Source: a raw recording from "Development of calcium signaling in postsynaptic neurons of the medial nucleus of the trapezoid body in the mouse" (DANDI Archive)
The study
The MNTB is an auditory brainstem relay of glycinergic neurons, each driven by a giant glutamatergic synapse, the calyx of Held. The authors imaged calcium in slices from mice aged one day to three weeks, spanning hearing onset (about day 12), while giving receptor agonists or trains of electrical stimuli.

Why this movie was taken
It is one of many recordings made to compare calcium signalling through different receptors across ages. Here NMDA, agonist of NMDA-type glutamate receptors, is applied to a slice from a female P14 mouse; dose and application time are not stored. Widefield GCaMP fluorescence brightens as calcium rises. Left: fluorescence at fixed contrast, not bleach-corrected. Right: change from each pixel's level in the first 40 s, smoothed and roughly bleach-corrected (dark grey none, black -5.4%, white +16.2%). Paired light and dark edges there suggest tissue movement, slowly darkening cells may be bleaching, and bands or uniform shifts may be optical. Motion is not corrected. Every second raw frame is kept, binned 4x4: 100 frames, about 6 s apart, 0 to 594.9 s. Scale not recorded; orientation may be rotated or mirrored. The recording was not selected for its content and may be uneventful.

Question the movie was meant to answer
Does calcium in MNTB neurons at this age change during a recording with NMDA application and, if so, when, in which cells and for how long?

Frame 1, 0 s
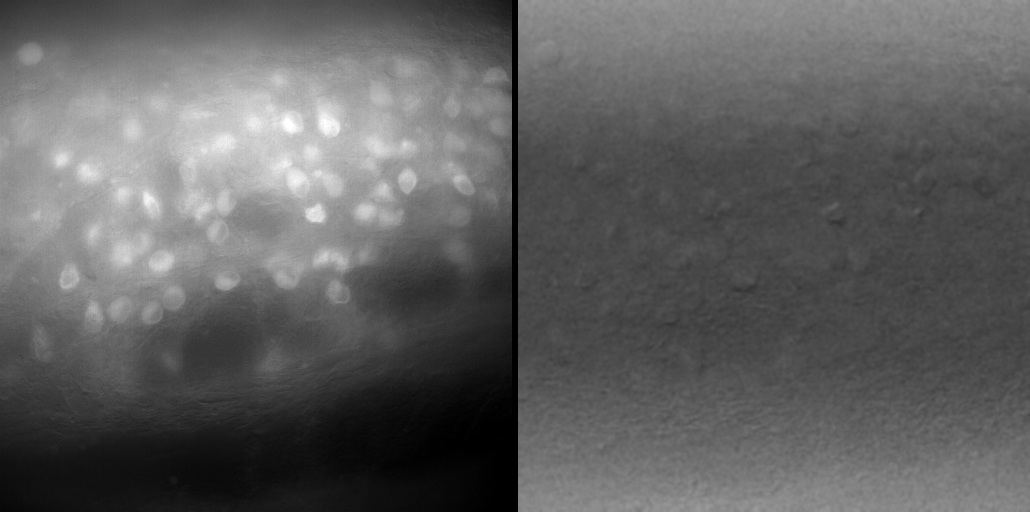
The MNTB's principal neurons lie here as a band of several dozen rounded, GCaMP-expressing cell bodies, packed among processes and out-of-focus cells that give a diffuse glow. In the intact brainstem each neuron is driven by one calyx of Held, whose glutamate acts mainly on fast AMPA receptors to fire it with precise timing; the neuron then sends glycinergic inhibition to other auditory nuclei. NMDA receptors add a slower current and admit calcium directly, but they need a co-agonist and are held back by magnesium near resting potential. Other work differs on what happens around hearing onset: one study reports falling NMDA-receptor expression, another that the currents persist but become faster, with GluN2A/2C receptors taking over [PMC5541344; PMC4929335]. GluN2C receptors are blocked less by magnesium [PMC6527682]. So at P14, about two days after hearing onset, the test is how much NMDA-driven calcium entry remains. Depolarisation could add entry through voltage-gated channels.

The neurons appear to be at baseline. Somata differ in brightness, but this probably reflects indicator expression and depth as much as resting calcium. Several show a brighter rim around a dimmer centre, consistent with GCaMP largely kept out of the nucleus. No soma stands out as a filled calcium rise in the change map: the faint paired edges suit slight tissue movement, and the broad shading is probably optical.

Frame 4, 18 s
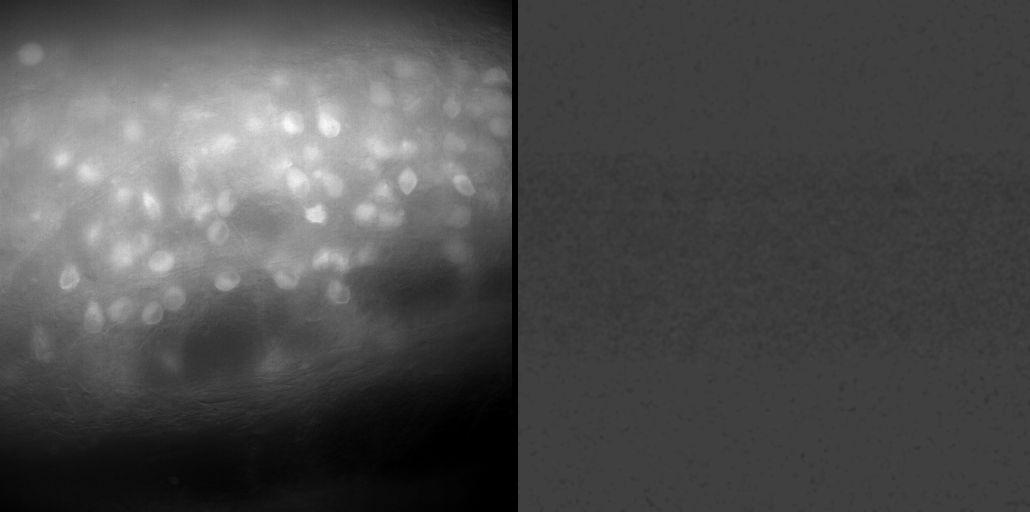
The principal neurons stay at a steady resting level, with no soma brightening or dimming on its own through these 18 seconds. The faint paired edges around cell bodies fade and the broad shading flattens across cells and empty background alike, so the slice was probably settling while the illumination or detection steadied; neither reads as calcium. The flat map is also partly built in, since these frames belong to its own reference period.

This quiet is plausible for the preparation: slicing cuts the neurons off from the cochlea, whose activity normally drives the calyces, and at rest MNTB neurons keep calcium low by pumping and exchanging it out. Single spikes or brief transients could still be missed at about 6 s per frame. Nothing yet indicates that NMDA has reached the cells, or that their NMDA receptors are admitting detectable calcium.

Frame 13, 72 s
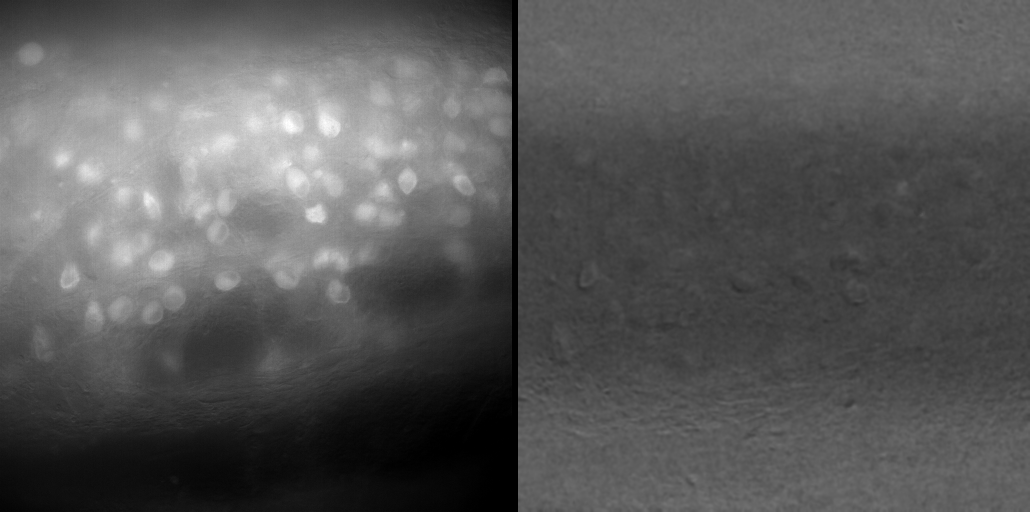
The principal neurons still show no convincing calcium response by 72 s. From about 48 s, faint light and dark edges outline several somata along one border of the nucleus and the neighbouring fibre-like texture, and they sharpen slowly. Because cells and fibres share this pattern, the slice is probably drifting sideways or in focus, perhaps as bath flow or tissue swelling nudges it. The late brightening lies mainly outside the soma band, including nearly cell-free tissue, so it is optical rather than neuronal.

One or two somata look slightly lighter, with little dark edge, from about 54 s. A small calcium rise cannot be excluded, but a shift in focus would do the same, and neighbouring neurons do not join in. If NMDA were already at the receptors in an effective dose, I would expect filled somata across much of the nucleus. Either it has not arrived, or magnesium block and low receptor number at this age keep entry below detection; these frames cannot separate the two.

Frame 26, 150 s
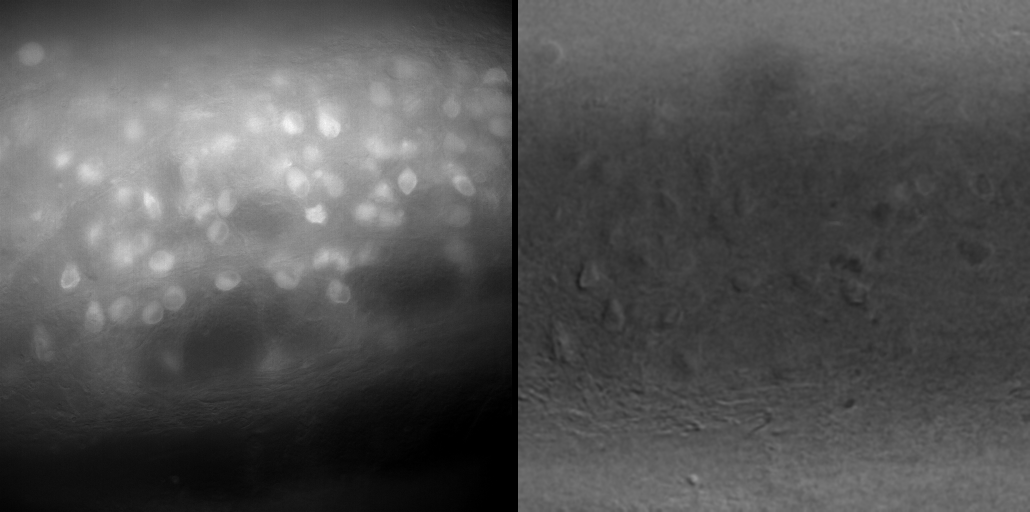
The principal neurons still give no clear calcium response by 150 s; what grows is displacement of the tissue. Paired edges change little until about 108 s, then by 126 s spread from the border somata to many cells inside the nucleus, with the fibres beside it sharpening too. Cells and fibres shifting together suggest the slice is moving or swelling. NMDA can swell neurons through sodium, chloride and water entry, but nothing here ties the movement to the drug.

A few somata on one side of the nucleus dim slowly. Bleaching or loss of focus is likelier than falling calcium, since resting neurons have little calcium left to lose. The slightly lighter soma noted earlier never strengthens and now looks mostly like an outline, weakening the case for a calcium rise there. A diffuse dim patch beyond the main soma band, present from 84 s, matches no cell and is probably optical. Whether NMDA has arrived remains unknown.

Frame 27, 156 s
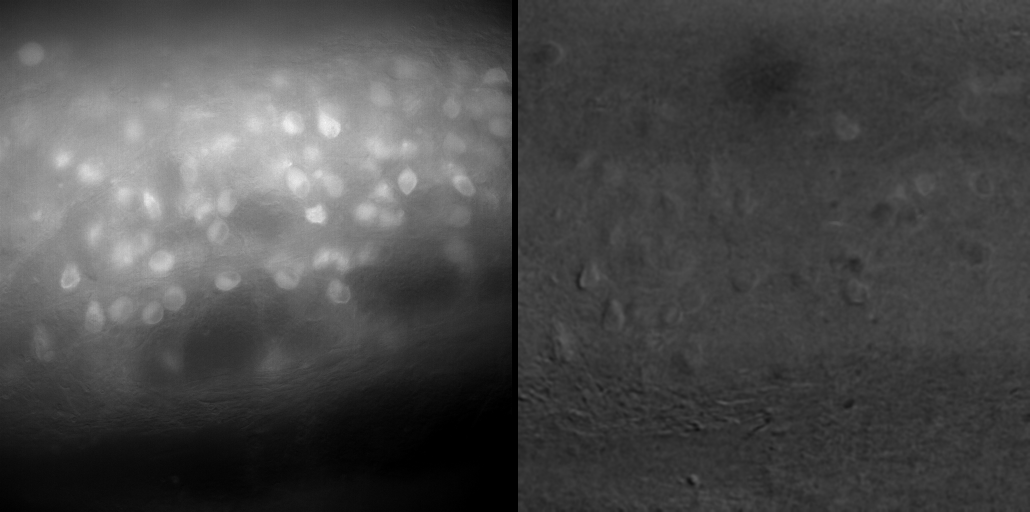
The principal neurons still show no nucleus-wide calcium rise in this 6 s step. The dim tissue on both sides of the soma band loses relative signal while the band itself becomes slightly lighter. A shift that abrupt, spanning cells, fibres and nearly cell-free tissue, is better explained by a change in illumination or stray light than by neurons.

One of the brightest somata, near the upper part of the band, now stands out faintly as a filled shape against its surroundings. This could be the start of calcium entry in a single cell. However, a fall in diffuse background light would take proportionally less from a bright soma and give the same look, so it needs to persist or strengthen in later frames.

The outlined border somata and adjacent fibres keep nearly the same edges, so the tissue displacement is holding rather than jumping. NMDA's arrival remains undetermined.

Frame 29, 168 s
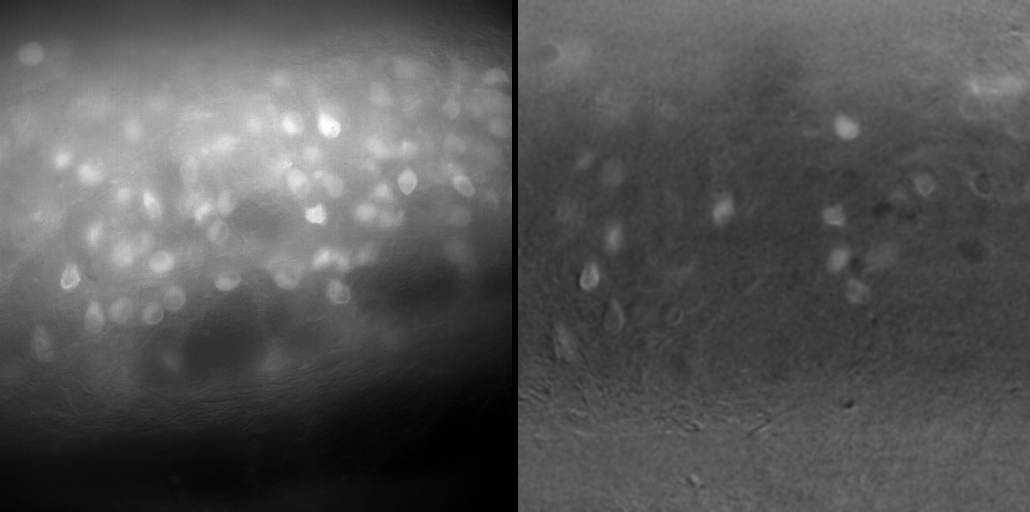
Calcium is now rising in individual principal neurons, the first convincing response of the recording. The bright soma flagged at 156 s fills clearly by 162 s and stays high at 168 s, so that faint signal was probably its real onset rather than a background effect. By 168 s about half a dozen more somata, scattered across the nucleus, fill as whole cell bodies without paired edges, so movement does not explain them. Most neighbours remain unchanged.

This staggered recruitment suits NMDA diffusing into the slice and opening receptors first in the neurons it reaches soonest or that carry the most receptors. Depolarisation would relieve magnesium block and could add calcium through voltage-gated channels. Spontaneous activity is less likely but not excluded.

A streak near one edge of the nucleus also brightens from 162 s, perhaps a process or out-of-focus cell. The sudden lightening on both sides of the band includes nearly cell-free tissue, so it is probably mostly optical.

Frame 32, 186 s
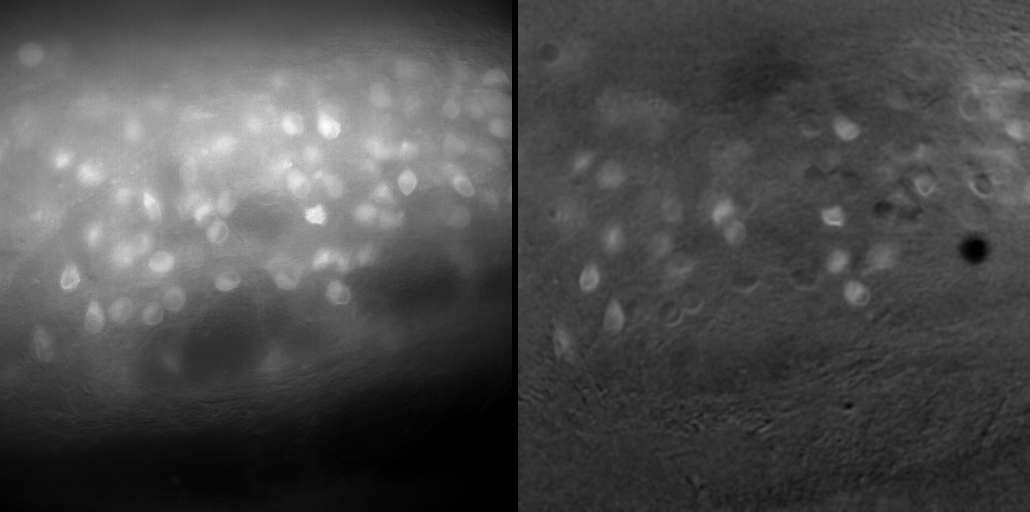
More principal neurons join the calcium rise while those already responding mostly stay high, so entry is outlasting a brief spike burst. The teardrop-shaped soma near the fibre border fills gradually from 168 to 186 s. A soma touching an early responder near the middle of the nucleus appears from 180 s, and two fainter ones nearby follow. This slow spread fits agonist building up in the slice with sustained NMDA-receptor entry, although many neighbours still show no response. The first responder is easing slightly.

One round, soma-sized spot behaves oppositely: faintly dim at 168 s, it darkens sharply by 174 s and goes on darkening to 186 s, where a faint soma had been visible. Resting neurons have little calcium to lose, so this cell is probably losing its indicator through a failing membrane, over tens of seconds rather than in one burst. Excitotoxic swelling is possible, but no preceding rise was seen.

The lightening outside the band collapses at 186 s while somata stay lit, supporting its optical origin. Crescent edges on border somata sharpen, so tissue is still shifting or swelling.

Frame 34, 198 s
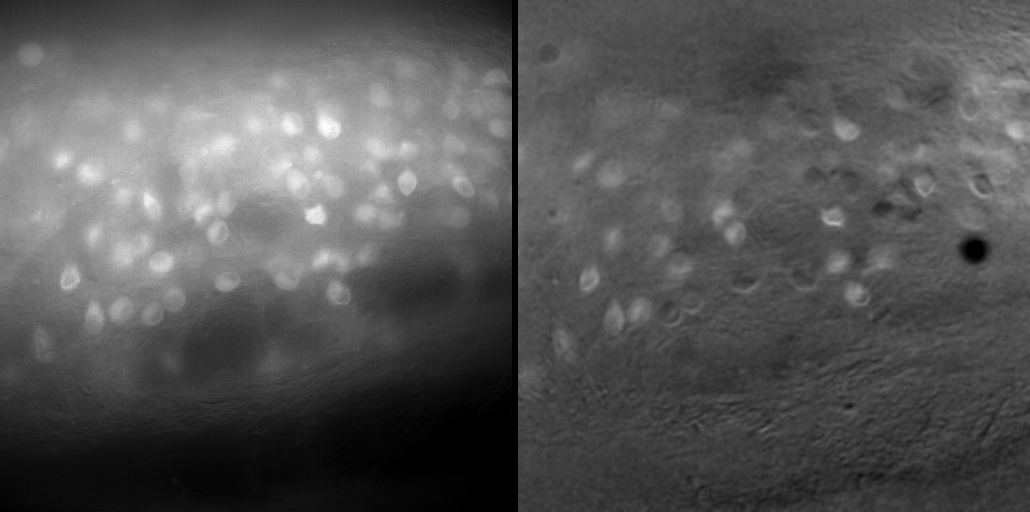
The calcium response is still recruiting neurons one at a time while some responders begin to ease. A soma beside the teardrop-shaped cell, silent at 186 s, fills by 192 s and brightens further by 198 s. The later partner of the touching pair near the middle of the nucleus also climbs, while its earlier neighbour slips slightly.

The new responder's next neighbours show only displacement outlines. A drug front alone should not separate such close cells, so they probably differ in depth, NMDA-receptor number or how far they depolarise.

The brightest responders now show a crescent edge because the slice has slid beneath them. Allowing for that movement, they have lost only about a tenth to a sixth of their rise since 186 s, so their calcium is easing slowly, through receptor desensitisation, extrusion or both, and calcium entry still nearly matches removal.

The round dark spot persists and deepens slightly, still favouring indicator loss. The slice has moved steadily in one direction since about 162 s, soon after the first neurons responded. Swelling of NMDA-exposed cells could drive this, but a change in bath flow could too.

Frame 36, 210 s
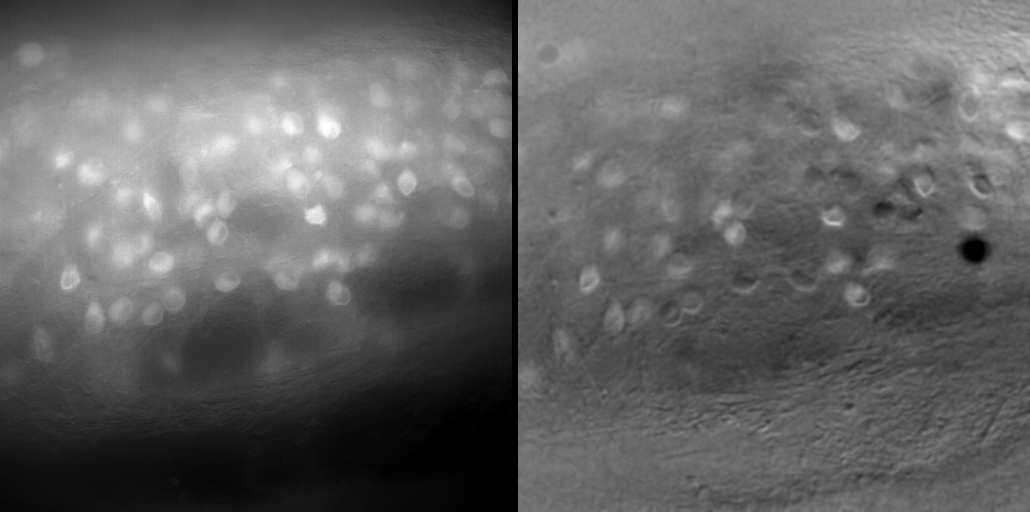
The calcium response is turning over: several principal neurons are falling back while others hold. The soma beside the teardrop-shaped cell, which filled only at 192–198 s, fades through 204 s and is faint by 210 s, and the teardrop cell eases too. In that late responder, removal now outpaces entry, through pumping and exchange and possibly because NMDA receptors desensitise or depolarisation wanes. Washout of a brief application is another possibility.

The touching pair near the middle of the nucleus stays lit, with the later partner now at least as bright as the earlier one. Neighbours therefore differ in duration as well as onset, which argues against a single shared drug time course setting every response. One blurred soma near the upper edge of the band strengthens modestly to 210 s, perhaps a deeper late responder.

Broad lightening of nearly cell-free tissue is optical and reduces contrast, so small declines elsewhere are uncertain. The round dark spot shows no recovery.

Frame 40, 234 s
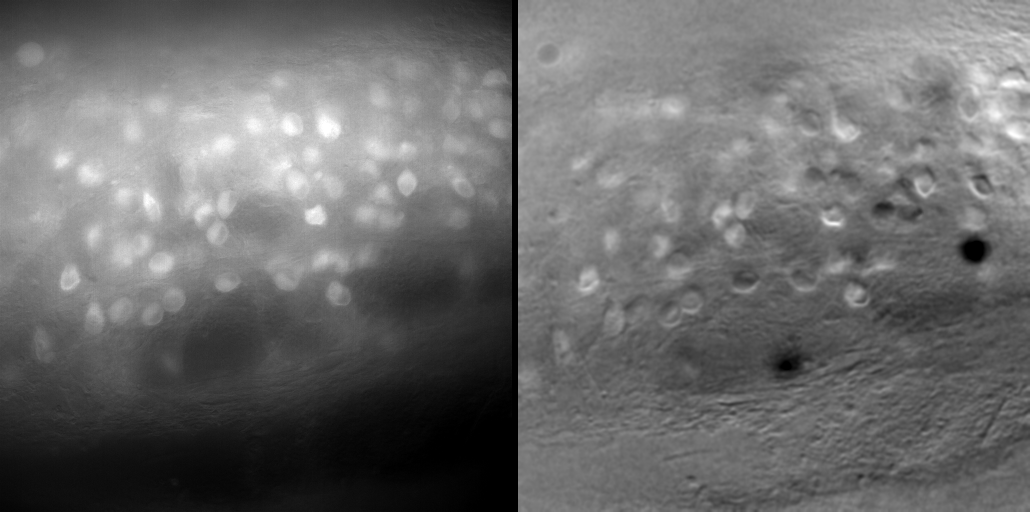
A second cell has probably lost its indicator while the calcium response continues piecemeal. Outside the main soma band, toward the fibres, a faint, blurred soma stays unremarkable to 222 s, then develops a dark core at 228 s that deepens and spreads by 234 s, as its glow disappears. With no visible preceding calcium rise, membrane rupture and GCaMP leakage fit better than calcium falling from rest. The first dark cell has not recovered. Two losses about a minute apart, both after calcium began rising, make NMDA excitotoxicity more plausible, but fragile slice-surface cells can also die spontaneously.

Among living neurons, a third soma beside the touching pair changes from an outline to a weakly filled shape by 222–228 s and holds. The pair stays lit, though its later partner eases. The brief responder beside the teardrop-shaped cell is back near baseline, so recruitment and recovery overlap.

The glow between the somata has also risen, by about 6% since 144 s across the nucleus but under 1% in the nearly cell-free margins. Out-of-focus neurons and processes are therefore probably raising calcium too, although swelling that changes light scatter could contribute and the quick optical swings continue.

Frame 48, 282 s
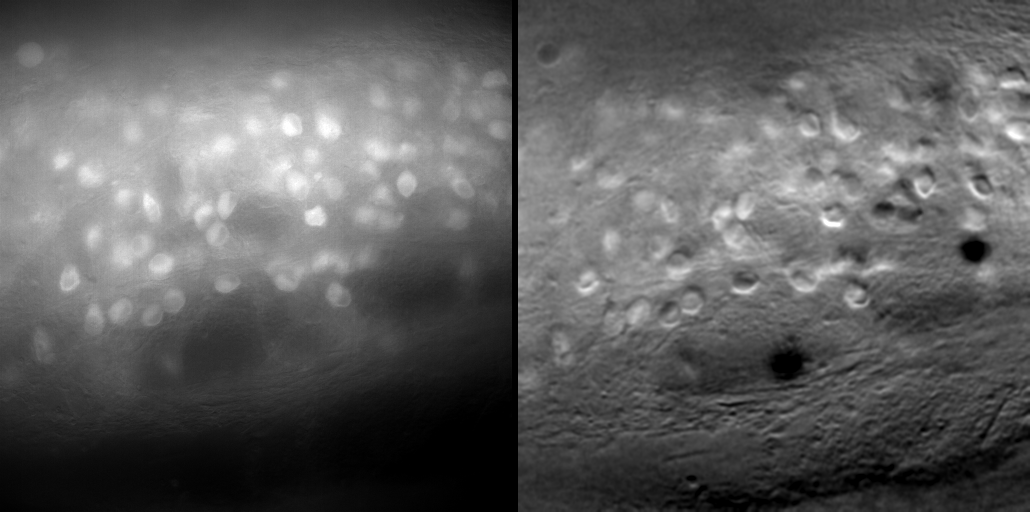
Recruitment continues in the principal neurons, and the response is now widespread though uneven: about a third of the distinguishable somata had risen by more than 2% by 234 s, and more join here. By 252 s, several blurred, probably deeper somata along the upper part of the band brighten within one or two frames. The clearest, near the nucleus's upper border, fills from almost nothing by 258 s and is fading by 282 s. The diffuse glow across the nucleus stays about 6% above its level at 144 s, as expected if many out-of-focus cells share the rise.

The soma beside the teardrop-shaped cell, which filled briefly at 192–198 s and recovered, fills again from about 260 to 282 s. It therefore kept its ability to admit and clear calcium, so desensitisation alone did not end its first response; renewed depolarisation or a local change in drug could have restarted entry.

In the touching cluster, the earliest responder stays lit and the third soma keeps filling, but the later partner falls from about 5% to 2%. A diffuse bright patch spreads around that partner; a deeper responder, refocusing or leaking indicator could each explain it.

The second dark cell widens until about 252 s, then stays dark, as does the first. The margins' abrupt darkening at 282 s is optical.

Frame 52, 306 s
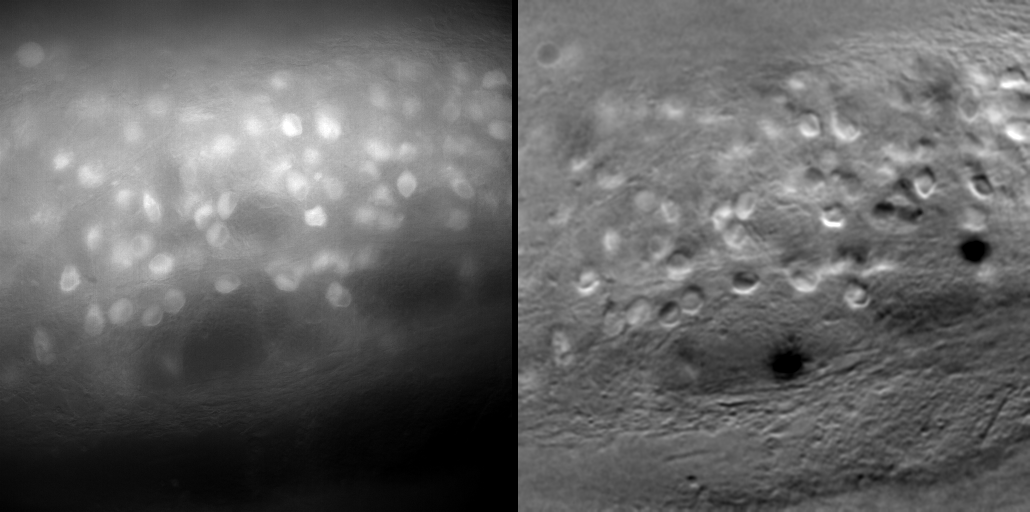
The principal neurons have settled into a slow phase: no soma newly fills over these 24 s, and those still raised change little. In the touching cluster near the middle of the nucleus the earliest responder remains lit and the third soma eases, while the later partner is already most of the way back to baseline. The fibre-side soma on its second response slips only slightly. In the cells still lit, calcium entry and removal are probably close to balance, as expected if NMDA is still present and some receptors have not desensitised. Slow clearance by overloaded pumps and mitochondria could look the same. The blurred upper-band somata fade slightly at most, so their recovery is slow.

The glow across the nucleus falls by about 2% between 288 and 306 s while the margins do not, so recovery has probably begun in the out-of-focus cells and processes.

Both dark cells stay dark without spreading further, consistent with finished indicator loss. The margins recover abruptly at 288 s, confirming that their darkening was optical, and a diffuse dim patch appearing at one end of the band by 306 s matches no cell in focus. The slice has slowed but has moved about a seventh of a soma diameter from its start, so fills must be judged against their edges.

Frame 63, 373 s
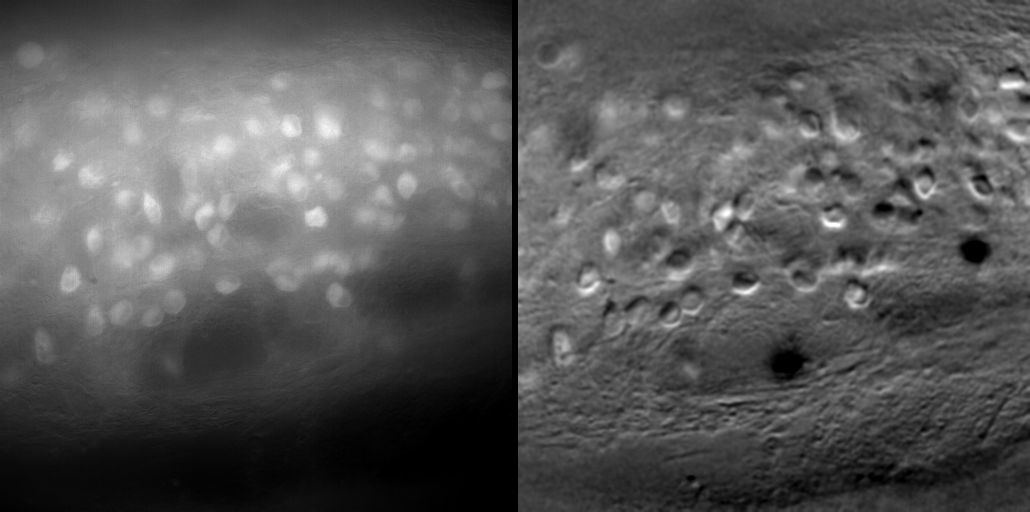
Recovery now dominates in the principal neurons, and no new soma convincingly joins the response. One soma just inside the fibre border loses its fill between about 306 and 330 s, leaving mainly an outline. The soma beside the teardrop-shaped cell holds its second response to about 350 s and then falls toward baseline by 373 s, so this episode lasted roughly 90 s. The soma beside the first dark cell drops from about 5% to 1%, and the third soma of the touching cluster also recovers. The nucleus's diffuse glow keeps falling. Calcium removal has probably overtaken entry as NMDA receptors desensitise or the agonist washes out; without the application time, these cannot be separated.

The upper-band cells diverge: the clearest is down by more than half, but others there stay raised or brighten. In the touching cluster the earliest responder climbs from about 6% to 9%, and the oval soma on the far side of the nucleus from 4% to 5%. Both outlines also sharpen, so drifting focus probably adds to this second, slow brightening; continuing entry or weaker extrusion could contribute.

Both dark cells stay unchanged, supporting permanent indicator loss. The wider darkening at 373 s spans nearly cell-free tissue and is optical, but the main recoveries began well before it.

